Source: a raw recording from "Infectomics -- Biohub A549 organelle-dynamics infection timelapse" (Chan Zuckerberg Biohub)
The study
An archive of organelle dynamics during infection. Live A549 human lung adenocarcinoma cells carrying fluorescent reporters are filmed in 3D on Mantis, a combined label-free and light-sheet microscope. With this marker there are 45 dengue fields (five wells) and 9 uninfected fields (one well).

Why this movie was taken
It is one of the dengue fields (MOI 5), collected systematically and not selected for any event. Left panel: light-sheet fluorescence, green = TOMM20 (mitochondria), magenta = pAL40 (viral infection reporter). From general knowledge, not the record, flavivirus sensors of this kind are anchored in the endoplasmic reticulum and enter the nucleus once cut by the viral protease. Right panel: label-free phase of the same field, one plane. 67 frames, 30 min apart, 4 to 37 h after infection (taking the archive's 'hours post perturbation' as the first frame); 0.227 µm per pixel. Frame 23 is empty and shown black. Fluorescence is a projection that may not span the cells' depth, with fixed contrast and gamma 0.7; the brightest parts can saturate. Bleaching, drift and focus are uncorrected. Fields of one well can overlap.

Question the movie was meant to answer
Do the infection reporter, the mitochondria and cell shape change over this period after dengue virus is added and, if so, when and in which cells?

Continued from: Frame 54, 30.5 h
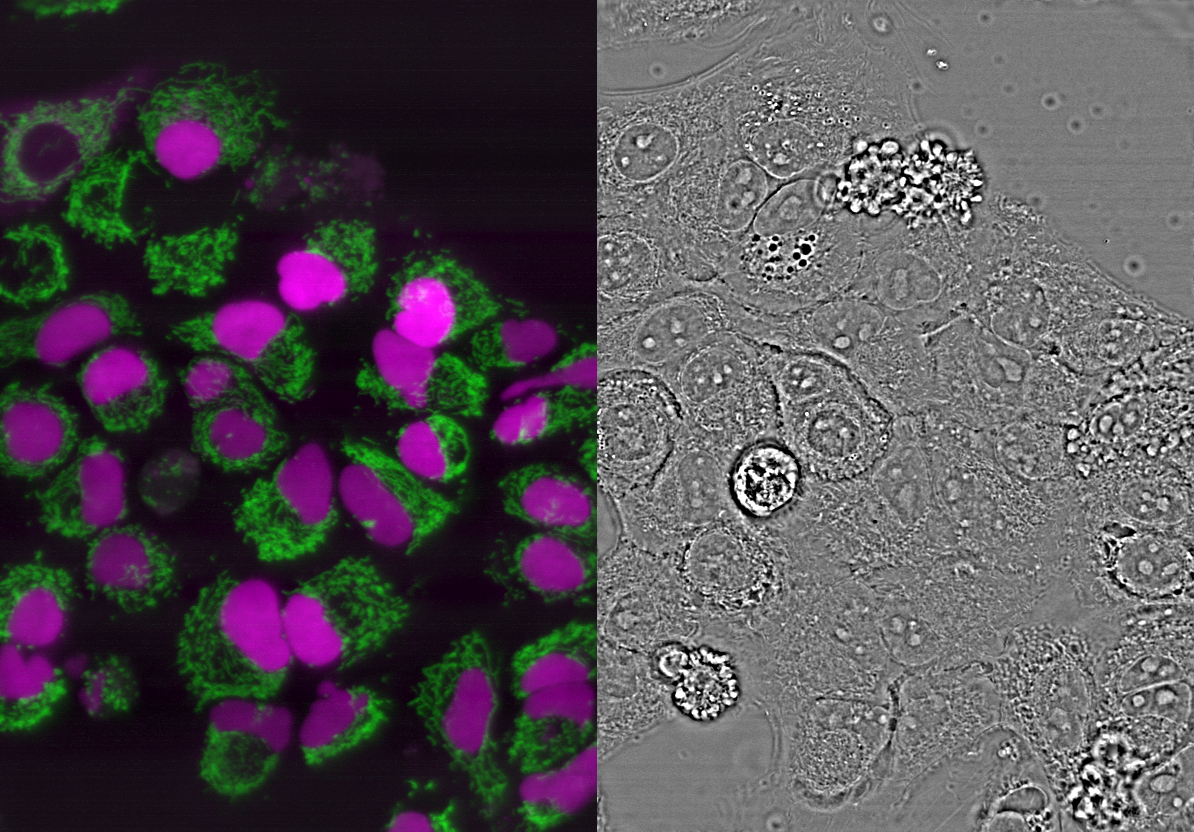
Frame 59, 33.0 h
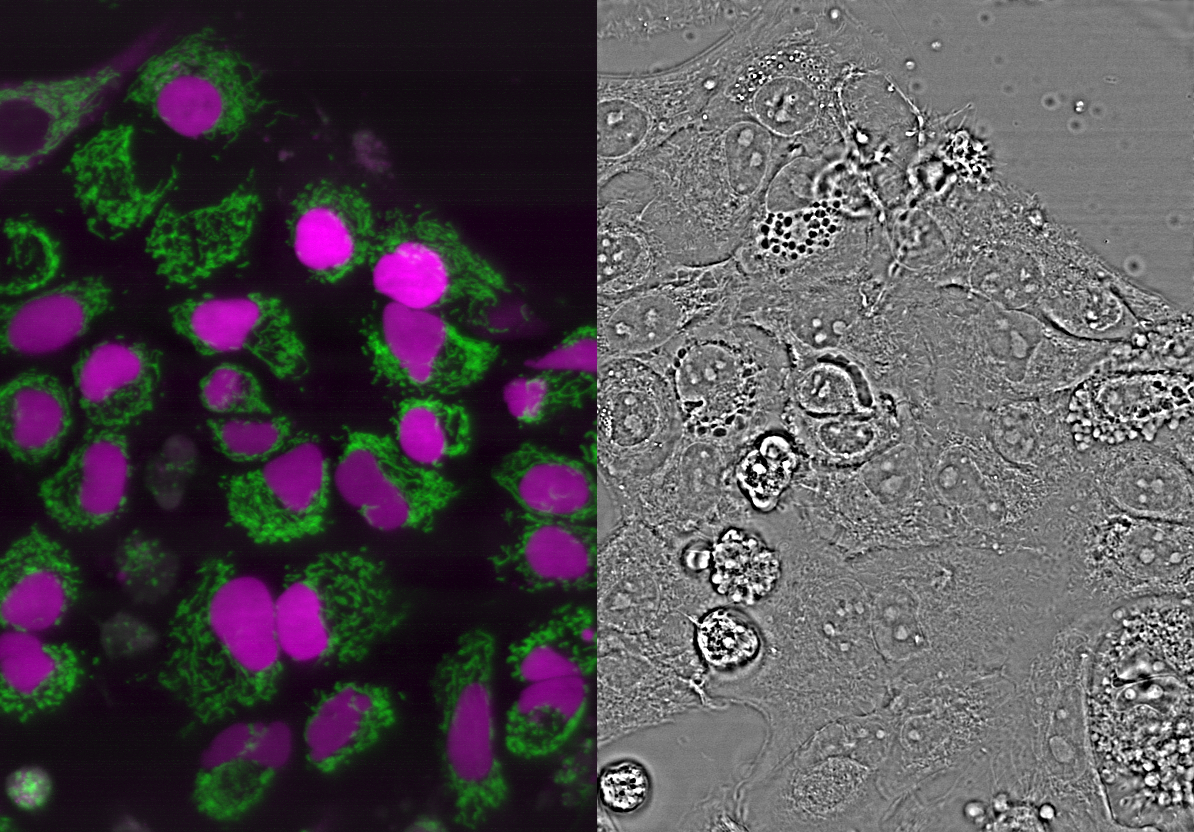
Death keeps spreading through the reporter-positive cells. A left-centre cell, still flat with beaded margins at 31 h, contracts from 31.5 h and is a bleb heap by 32.5 h, its reporter faded and TOMM20 broken into puncta. Two lower-edge cells also lose nuclear reporter by 32.5 h as blebs appear there, probably further deaths. The lower-left corpse is a smooth sphere by 31.5 h, repeating the probable secondary necrosis, while the sister corpses break into stringy debris.

The central pair may be undergoing entosis, live-cell engulfment: the lower cell's nucleus flattens as a crescent-shaped gap opens around its neighbour, though tight overlap could look similar. Both keep TOMM20 and nuclear reporter.

A right-edge nucleus dims by 33 h while its cell stays flat, suggesting leakage or a depth shift. Droplets or vacuoles multiply in the reporter-poor cell and gather around a central-left reporter-positive nucleus, so they are not activation-specific. Survivors keep tubular mitochondria, and the upper-left nucleus stays dark.

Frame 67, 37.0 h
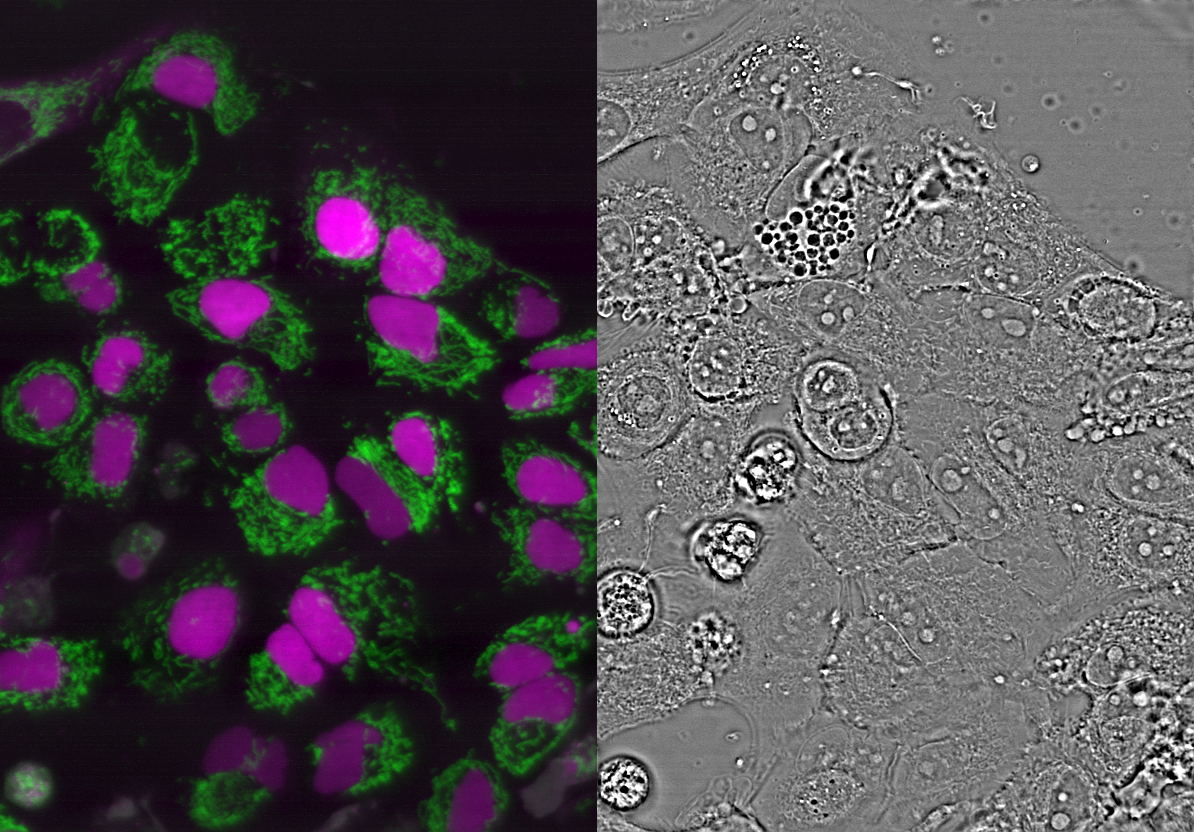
The dengue-exposed island ends with death and division side by side in reporter-positive cells. The lower-middle cell releases its nuclear reporter by 34.5 h as it rounds, divides around 35 h, and by 35.5 h has two flattening daughters with refilled nuclei, so late reporter signal still permits a full cell cycle. A left-edge neighbour instead shrinks into blebs by 34.5 h around a small, condensed reporter-filled nucleus, suggesting apoptosis. It fades to haze and is a smooth sphere by about 36 h, again probably secondary necrosis. An upper-left-centre cell abruptly contracts and blebs at 37 h, perhaps beginning to die.

The right-edge nucleus regains nearly all its reporter by 33.5 h, so transient rupture or depth fits better than lasting loss. The central pair's gap closes inside one rounded outline, but both nuclei remain intact and the lower is oval again, leaving entosis unproven. Vacuoles clear from the central-left cell but enlarge in the reporter-poor one. Upper-left and reporter-poor nuclei stay dark, and survivors' mitochondria remain tubular, with dimming no greater than in uninfected wells, so reporter activation has no consistent mitochondrial signature here.

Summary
In these A549 cells, pAL40 probably reads out dengue protease: NS2B-NS3 made on the endoplasmic reticulum would cut it, freeing fluorescent protein to enter the nucleus. At 4 h the reporter is mostly cytoplasmic haze and puncta. The oval-nucleus cell's nucleus fills from about 5 h, and others follow between about 9 and 16 h, close to a similar sensor's timing (PMC9640912: from 8 h, half-maximal near 14 h). Two upper daughters born near 14 h activate last and saturate by about 24 to 25 h. The pool behaves as soluble protein, spreading through the cell at mitosis and refilling daughter nuclei within about half an hour. Reporter-positive cells divide until at least 35 h, so activation does not impose a general cycle arrest. They begin collapsing into blebs at about 19 h, singly until 26 h and more often from 29.5 h, as in apoptosis. Many survive to 37 h. TOMM20 networks change with mitosis and cell shape but stay tubular in survivors, fragmenting or fading mainly as cells die.

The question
Largely yes for reporter and shape, no for mitochondria. Reporter and TOMM20 overlap at 4 h and become mutually exclusive by about 13 h (correlation +0.33 to -0.19), as in a second dengue well, while three uninfected fields keep the overlap (above +0.2) to 37 h. Non-dividing cells shift too, so neither mitosis nor imaging explains it. TOMM20 dims equally without virus and tubule lengths overlap, so no infection-linked change is evident, though subtle ones could be missed. Shape changes twice: transient rounding at division, and irreversible blebbing from about 19 h (collapses at 25, 26, 29.5, 30.5 and 32 h). High-contrast rounded or blebbed material covers about 7% of the phase field by 37 h in both dengue wells but about 1% in uninfected fields, so late death goes with dengue. Without viral staining, and with one uninfected well, no single death can be assigned to virus. The reporter-poor cells may be infected unseen, so they are not internal controls.

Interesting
1. One upper-left cell keeps reporter in its cytoplasm and its nucleus dark through 37 h, as uninfected cells do. It may have escaped or suppressed infection, or carry a poorly cleavable sensor. The exclusion is clear, the cause unknown. Stain for NS3 and double-stranded RNA after filming, and compare interferon-blocked cells.

2. Two sisters born around 25 h from an early activator collapse within about an hour of each other, at 29.5 and 30.5 h. They may share inherited viral load or apoptotic proteins, though contact or chance could explain one pair; confidence is low. Track many lineages with a caspase reporter, comparing sisters with unrelated neighbours in infected and uninfected fields.

3. The central pair forms when a daughter born at 17.5 h settles against a neighbour; they share one rounded outline by 18 h and still do at 37 h, with both nuclei intact. This could be a long-lived cell-in-cell structure or just tight overlap; confidence is moderate at best. Rounded outlines around two nuclei also occur in uninfected fields, so infection may not be needed. Resolve it with 3D membrane labelling and a lysosomal marker, then test ROCK inhibition.

